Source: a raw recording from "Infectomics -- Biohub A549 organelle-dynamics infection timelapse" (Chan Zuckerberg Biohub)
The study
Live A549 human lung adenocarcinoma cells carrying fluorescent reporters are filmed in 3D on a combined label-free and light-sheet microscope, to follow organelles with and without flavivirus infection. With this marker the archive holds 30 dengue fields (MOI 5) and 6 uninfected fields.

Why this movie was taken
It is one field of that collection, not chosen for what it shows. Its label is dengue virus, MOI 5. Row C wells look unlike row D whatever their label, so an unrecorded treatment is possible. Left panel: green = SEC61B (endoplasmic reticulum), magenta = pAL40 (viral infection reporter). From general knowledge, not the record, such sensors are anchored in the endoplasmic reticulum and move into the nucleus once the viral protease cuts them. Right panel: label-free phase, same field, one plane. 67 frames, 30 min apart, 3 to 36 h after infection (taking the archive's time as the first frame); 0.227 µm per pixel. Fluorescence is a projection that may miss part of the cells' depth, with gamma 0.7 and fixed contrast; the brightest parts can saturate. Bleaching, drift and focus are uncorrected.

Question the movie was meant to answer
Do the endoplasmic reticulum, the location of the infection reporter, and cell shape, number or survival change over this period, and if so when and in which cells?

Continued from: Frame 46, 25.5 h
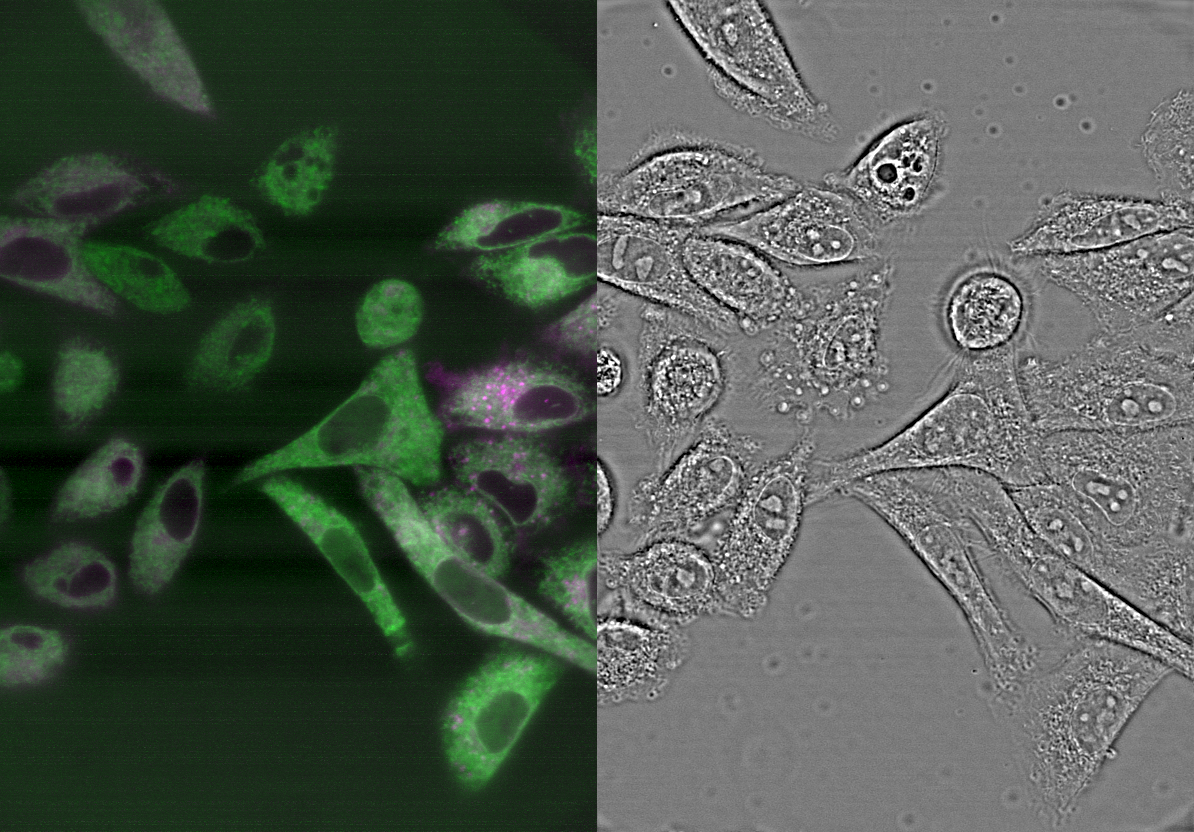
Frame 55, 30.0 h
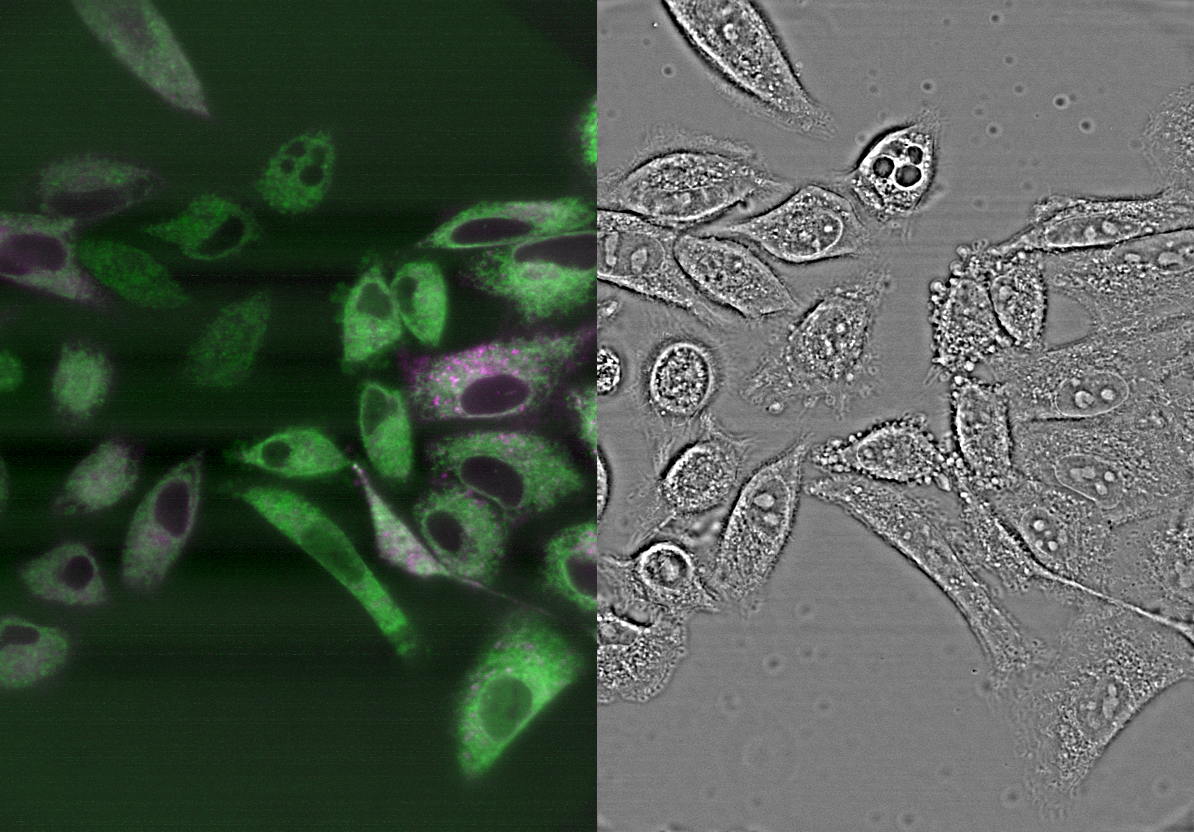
Two more cells complete mitosis, so division still succeeds near 30 h. The upper central sphere persists through 27.0 h and is two blebbing daughters with re-forming SEC61B-rimmed nuclei by 27.5 h, ruling out early death. It stayed rounded for at least 2 h, longer than most earlier divisions; one such cell cannot implicate the virus. The central cell retracts by 27.0 h with SEC61B folds in its nuclear region, is a sphere at 27.5-28.0 h and splits into two violently blebbing halves by 28.5 h. These smooth into daughters that are respreading by 30.0 h, so the blebbing was cytokinetic rather than apoptotic.

The long oblique cell moves its nucleus and cell body away toward the lower right, leaving a swollen rear on a thin tether, probably because its tail stays adherent.

The veil over the lower nucleus of the right sister pair comes and goes between 25.5 and 27.5 h, with SEC61B as well as pAL40, and is gone by 28.0 h, favouring overlying ER. No nucleus convincingly gains reporter. The tapered cell keeps several large vacuoles, and the mid-left cell stays contracted without dividing.

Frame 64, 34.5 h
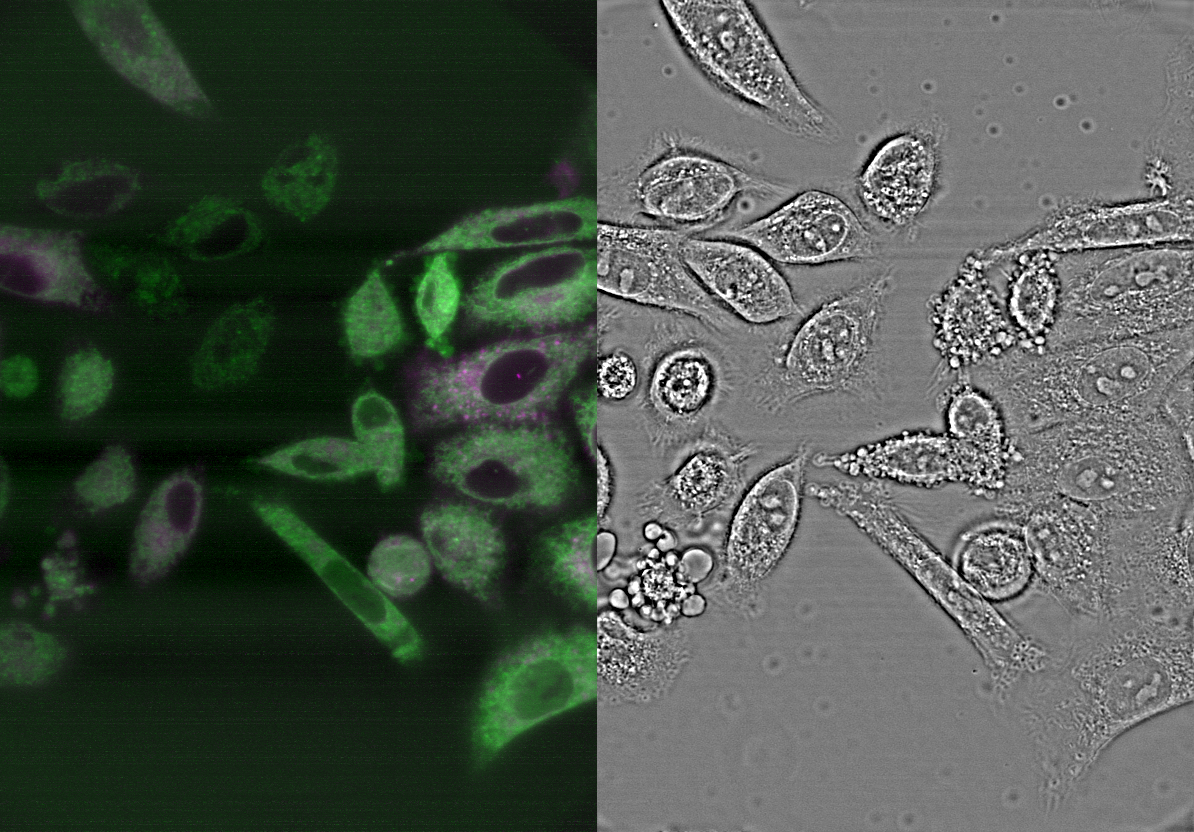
The first convincing cell death in the field now appears. The small lower-left cell stays attached with a small dark nucleus through 33.0 h, but by 33.5 h it has shrunk into a knobbly body with broken SEC61B, and by 34.0 h it has burst into large blebs that persist at 34.5 h. No intact nucleus remains, which suggests apoptosis; the earlier cytokinetic blebs smoothed into daughters. No nuclear pAL40 preceded it, so a viral cause is unproven.

The pAL40-containing spindle on the tether withdraws into a spiky body by 33.0 h and is a smooth sphere from 33.5 to 34.5 h, much larger than the body at 33.0 h and with no tether left. This may be mitotic rounding after the rest of the cell was pulled back along the tether, but detachment or early death remains possible. It also makes my "swollen rear" reading uncertain.

The upper central right-hand daughter shrinks from about 32 h, its SEC61B concentrating and its margin blebbing, probably stress. The tapered cell loses its vacuoles between 34.0 and 34.5 h. The pAL40-rich nucleus holds a persistent small spot but stays dark, unlike diffuse protease-driven entry.

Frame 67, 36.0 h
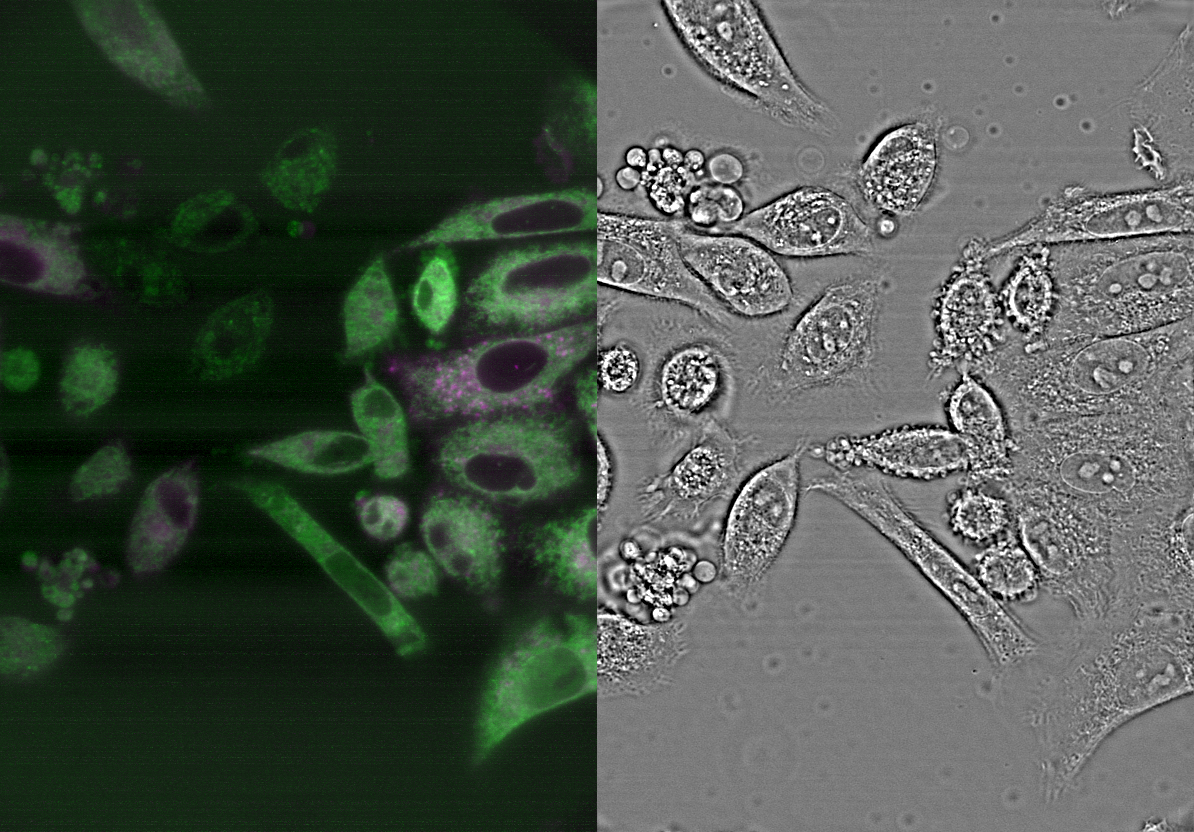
A second cell now dies at upper left, so the lower-left loss at 34 h was not isolated. At 34.5 h it is still attached, with a dark oval nucleus. By 35.0 h it has collapsed into a small body with a large bleb, and by 35.5 h it is a burst of large blebs with fragmented SEC61B. The speed and blebbing suggest apoptosis. As before, no rise in nuclear pAL40 preceded it, so dengue, stress or an unrecorded treatment could be responsible.

The smooth sphere probably was mitotic: by 35.5 h it is a contorted, constricted pair, and by 36.0 h two small bodies, one with SEC61B around dark compartments. Both still bleb, so a failed division is not excluded.

The shrunken upper central daughter keeps a SEC61B-rimmed nucleus, so it is stressed but intact. The pAL40-rich cell's nucleus stays dark. Through 36 h, no cell shows convincing protease-driven reporter entry, which leaves infection undetected rather than disproved.

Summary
SEC61B marks the ER and nuclear envelope, the membranes where dengue is known to make and process its proteins. The pAL40 sensor should enter the nucleus once viral protease cuts it. Through 36 h pAL40 instead stayed cytoplasmic, shifting between puncta, clusters beside nuclei and spread ER. Nuclei sampled at 3.0, 14.5, 22.5 and 36.0 h never exceeded about 0.6 of the cytoplasmic level.

The cells proliferated. Twelve divisions finished between 4 and 28.5 h, most within an hour of rounding. SEC61B cleared from the spindle region, then rebuilt nuclear rims and a peripheral network. Two pAL40-rich divisions (13.0 and 15.5 h) left no obvious nuclear reporter.

Stress became clearer late. Two cells burst into blebs, probably by apoptosis, at 33.5-34 h (lower left) and 35-35.5 h (upper left). By 36.0 h several left and central cells were small, rounded or blebbing, and some had patchy SEC61B, while several right-hand cells stayed flat with ER networks. A last probable division at 35.5-36 h remained unresolved.

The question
The movie answers it partly. ER organisation changed mainly with mitosis, vacuoles, cell spreading and, late, contraction or death; no lasting ER change is attributable to dengue. The reporter gave no infection signal, and comparison fields make that meaningful. In a row D dengue field of the same experiment, pAL40 was concentrating in nuclei by about 10 h and was 2-8 times brighter there than in cytoplasm in six of seven sampled nuclei at 14.5 h, so the sensor and virus worked there. In this field nuclei stayed as dark as in an uninfected row C field (about 0.3-0.5 of cytoplasm at 32.5 h), and another row C dengue field also showed no entry.

Division added cells, while two deaths removed some late; movement across the field edges prevents a true count. The late stress does not need the virus: the uninfected row C field also held small, rounded, blebbing cells by 27-36 h, including a pair that followed a rounded cell. General dimming does not need it either, since the brightest SEC61B fell to about 40% of its start in both fields, as bleaching would cause. With one or two fields per condition, infection that produces too little protease to detect is not excluded.

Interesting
1. The reporter stayed silent in row C dengue fields but responded in row D. The row C cells may have been protected by an unrecorded treatment, or received little infectious virus; nothing in the movie decides between them. In U2OS cells a similar ER-anchored sensor began entering nuclei about 8 h after infection (PMC9640912), so timing alone is an unlikely explanation. Staining for viral antigen or double-stranded RNA, and the plate record, would settle it.

2. Vacuoles appeared, merged or shrank within 30-60 minutes, and one daughter inherited almost all of them at 12.0 h, then lost them by 13.0 h. They are phase-dark where dense nucleoli are bright, so fluid is likelier than lipid; they may be macropinosomes or swollen endosomes. Fluid-phase dextran, endosome markers and a lipid-droplet dye would distinguish them.

3. Nuclear compartments came in two kinds. After division, clefts often closed into a single oval within 1-2 h, probably envelope folds. The upper-right cell instead kept two unequal SEC61B-rimmed compartments from about 5 to 21.5 h, yet divided by 23.0 h, so it was either stably lobed or binucleate. Chromatin and lamin markers in 3D would tell which.

